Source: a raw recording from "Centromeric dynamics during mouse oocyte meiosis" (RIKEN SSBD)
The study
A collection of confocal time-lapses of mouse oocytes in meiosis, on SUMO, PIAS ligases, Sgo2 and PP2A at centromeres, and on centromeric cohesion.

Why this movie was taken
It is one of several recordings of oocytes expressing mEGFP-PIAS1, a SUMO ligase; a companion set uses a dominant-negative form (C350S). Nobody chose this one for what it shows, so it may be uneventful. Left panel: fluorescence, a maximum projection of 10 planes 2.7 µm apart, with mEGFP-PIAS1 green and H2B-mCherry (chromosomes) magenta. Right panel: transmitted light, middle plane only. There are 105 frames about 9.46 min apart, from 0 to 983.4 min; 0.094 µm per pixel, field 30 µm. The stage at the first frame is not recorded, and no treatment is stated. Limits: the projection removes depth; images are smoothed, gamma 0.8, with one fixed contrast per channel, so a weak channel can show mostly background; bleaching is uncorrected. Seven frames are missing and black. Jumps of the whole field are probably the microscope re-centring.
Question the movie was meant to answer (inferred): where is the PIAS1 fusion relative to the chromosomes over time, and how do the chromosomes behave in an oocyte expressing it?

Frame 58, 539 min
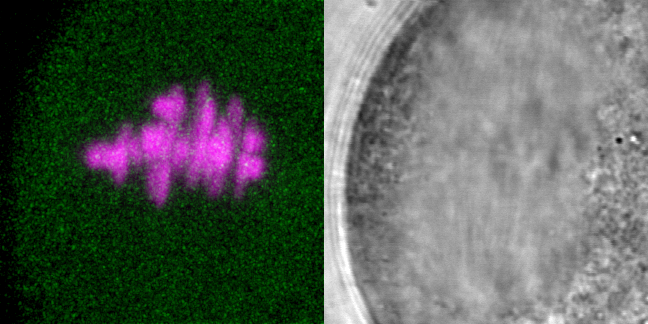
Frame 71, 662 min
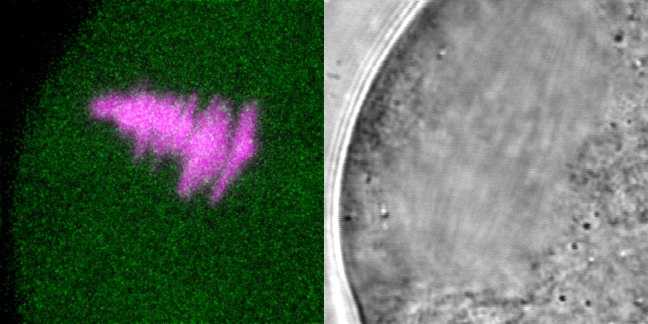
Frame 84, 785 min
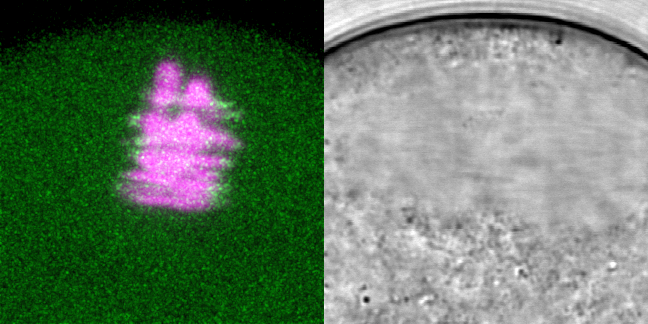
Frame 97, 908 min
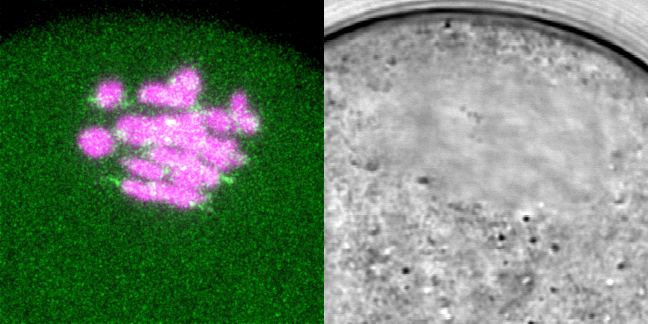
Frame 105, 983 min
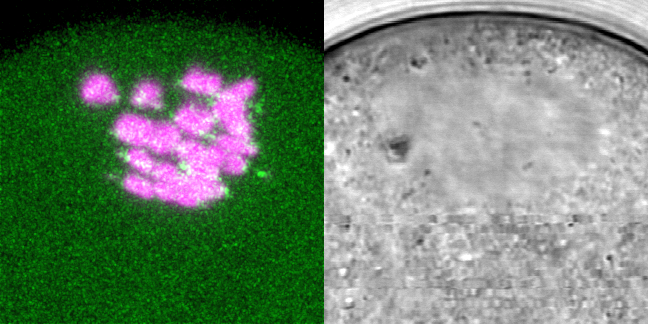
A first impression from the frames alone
Cortex-side bivalents are repeatedly less stretched than inner ones. Compact or trailing bodies lie at the cortex-facing end at 530–539, 785–813 and 908–983 min, and that end is a narrow tail at 615–671 min, while long slender rods dominate the inner side. The pattern stays with the cortex after cortex and rods turn together by about 65–70°, which argues against a fixed optical gradient. By inference, spindle force may be uneven across the equator, either because the outer spindle on that side is short or bent against the cortex, or because particular bivalents are persistently defective.

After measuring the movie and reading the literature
Chromosomes near the egg's edge look blunter
In two of four mouse eggs that could be measured, both stalled in the first meiotic division, the chromosome pairs nearest the cell edge look clearly shorter and blunter than those facing the cell centre, but in flattened images this is at least partly chromosome arms poking out of the spindle, and weaker pulling is not shown.

In meiosis I, homologous pairs (bivalents) are pulled toward opposite spindle poles and lengthen. This oocyte does not divide within the movie; its spindle lies along the cortex, so one edge of the plate faces the cortex and the other the cytoplasm.

The test that the claim needs, kinetochore pairs with tubulin in 3D, cannot be run on a projection. The nearest substitute came out weak. PIAS1 dots mark chromosome ends after about frame 82, and with equal dot numbers their span is 8.1 µm on the cortex side and 9.0 µm on the inner side, smaller in 10 of 14 frames. Weaker pulling is therefore not shown.

The shape difference is real. In frames 58-95 the longest run along the spindle is 8.4 µm in the inner third and 5.5 µm in the cortex third, shorter in 33 of 33 frames at every threshold. Edge against edge, which allows for the symmetric taper of a round plate in projection, gives 6.6 vs 3.1 µm and 7.7 vs 3.4 µm before and after the turn begins. The cortex direction changes by about 70° and the blunt edge keeps to it. It begins by frames 40-57 and weakens at the end.

Of five other movies, L14, also undivided, repeats it (32 of 37 frames). L4, which divides, and dominant-negative L28 show the same sign weakly (9/13, 10/18); two were not testable. So it is strong in 2 of 4 measurable oocytes and cleanly absent in none. Arrest, lateral spindle, PIAS1 and chance cannot be told apart.

The best-supported reading is that arms stick out of the spindle on the cortex side. Chromatin reaches 1.9 µm past the last dot there and 0.5 µm on the other edge, greater in 12 of 14 frames. This is one oocyte, late. Cortical confinement is tempting, since the plate lies nearer the clear zone's edge where the effect is strong, but distance to the cell edge does not separate strong from weak movies, and a protruding tip shortens that distance by itself. Parked odd bivalents are not excluded, nor is a spindle edge bent into depth, which the projection would turn into this picture. Fixed optics and saturation are excluded.

The source paper was not found; only the record was read. The nearest result is radial: with halved KIF11, inner bivalents stretch and outer ones do not, and controls show no spatial bias (PMC12457643). What is left as new is one-sidedness toward the cortex, in two oocytes, with its cause untested.

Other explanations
(1) Weaker stretch on the cortex side, i.e. the known outer-equator weakness made one-sided by the nearby cortex, ~20%. For: plate-to-clear-zone gap is 0-1.5 µm in strong stretches and 2.9-3.7 µm in weak ones; within each of 4 movies a smaller gap to the cell edge goes with a blunter cortex edge (rho 0.26, 0.55, 0.29, 0.54). Against: median gap to the cell edge does not separate strong movies (4.5, 3.7 µm) from weak (3.9, 3.6 µm); L6 frames 96-105 weaken at a gap of 0.6 µm; a protruding tip itself shortens the gap, so the two measures are coupled; dot span falls only ~10%.
(2) Particular large or defective bivalents parked on that side, ~20%. For: a similar tip in frames 66-74 and 84-91, and onset by frames 40-57, before the spindle is fully lateral. Against: a second oocyte has the same side. Identities cannot be tracked through overlap.
(3) Rods end-on, or an outer spindle edge bent into depth, ~12%. A tilted flat disc is symmetric and does not give 19/19 one-sided, but a bend would. Depth is missing, so not excluded.
(4) Threshold, saturation or fixed optics, <3%: threshold sweep, nearly unsaturated frames 58-74, 70° turn.
(5) PIAS1 overexpression: not testable, no control without it.

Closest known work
Nearest, passages read: PMC12457643 (EMBO Rep 2025, Kif11 haploinsufficiency). Same: in mouse oocyte MI, bivalents in the inner equator stretch while those in the outer region do not when KIF11 is halved; it says outer bivalents also stretch later in normal oocytes, citing Takenouchi et al. 2024 (not opened). Different: radial about the spindle axis, not cortex against cytoplasm; its controls show no spatial bias in inter-kinetochore distance. Left as new: only the one-sidedness toward the cortex, in 2 of 4 oocytes.
PMC6063951 (passages read; Nat Commun 2018): kinetochores facing the cortex more stretched (0.70 vs 0.46 µm), more tubulin on the cortical half. Different: along the spindle axis, within one bivalent.
PMC3816256 (passages read): Sgol2 limits bivalent stretching through MCAK; no cortex-side effect in the passages read.
PMC11423871 (passages read): forces perpendicular to the spindle axis order MII chromosomes; no stretch gradient in the passages read.
PMC8448345 (search abstract only): MII spindle kept close and parallel to the cortex.

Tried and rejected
Threshold artefact hiding thin threads: threads exist, but the result holds at 0.25x threshold. Envelope width by thirds: reverses at frames 97-105 (0/9) where scattered bodies inflate it. Outline skew as direction test: not decisive and largely against (7/34). Raw dot span as evidence of weaker stretch (14/14): mostly a dot-count bias; matched counts give 10/14 and ~10%. Cortex-side centromeres farther apart than inner ones: rejected. Gap to the cortex as the cause: does not separate strong from weak movies. Brightness as compaction: 169/188 inner/outer at 67-74 but 198/192 at 83-88, inconclusive.

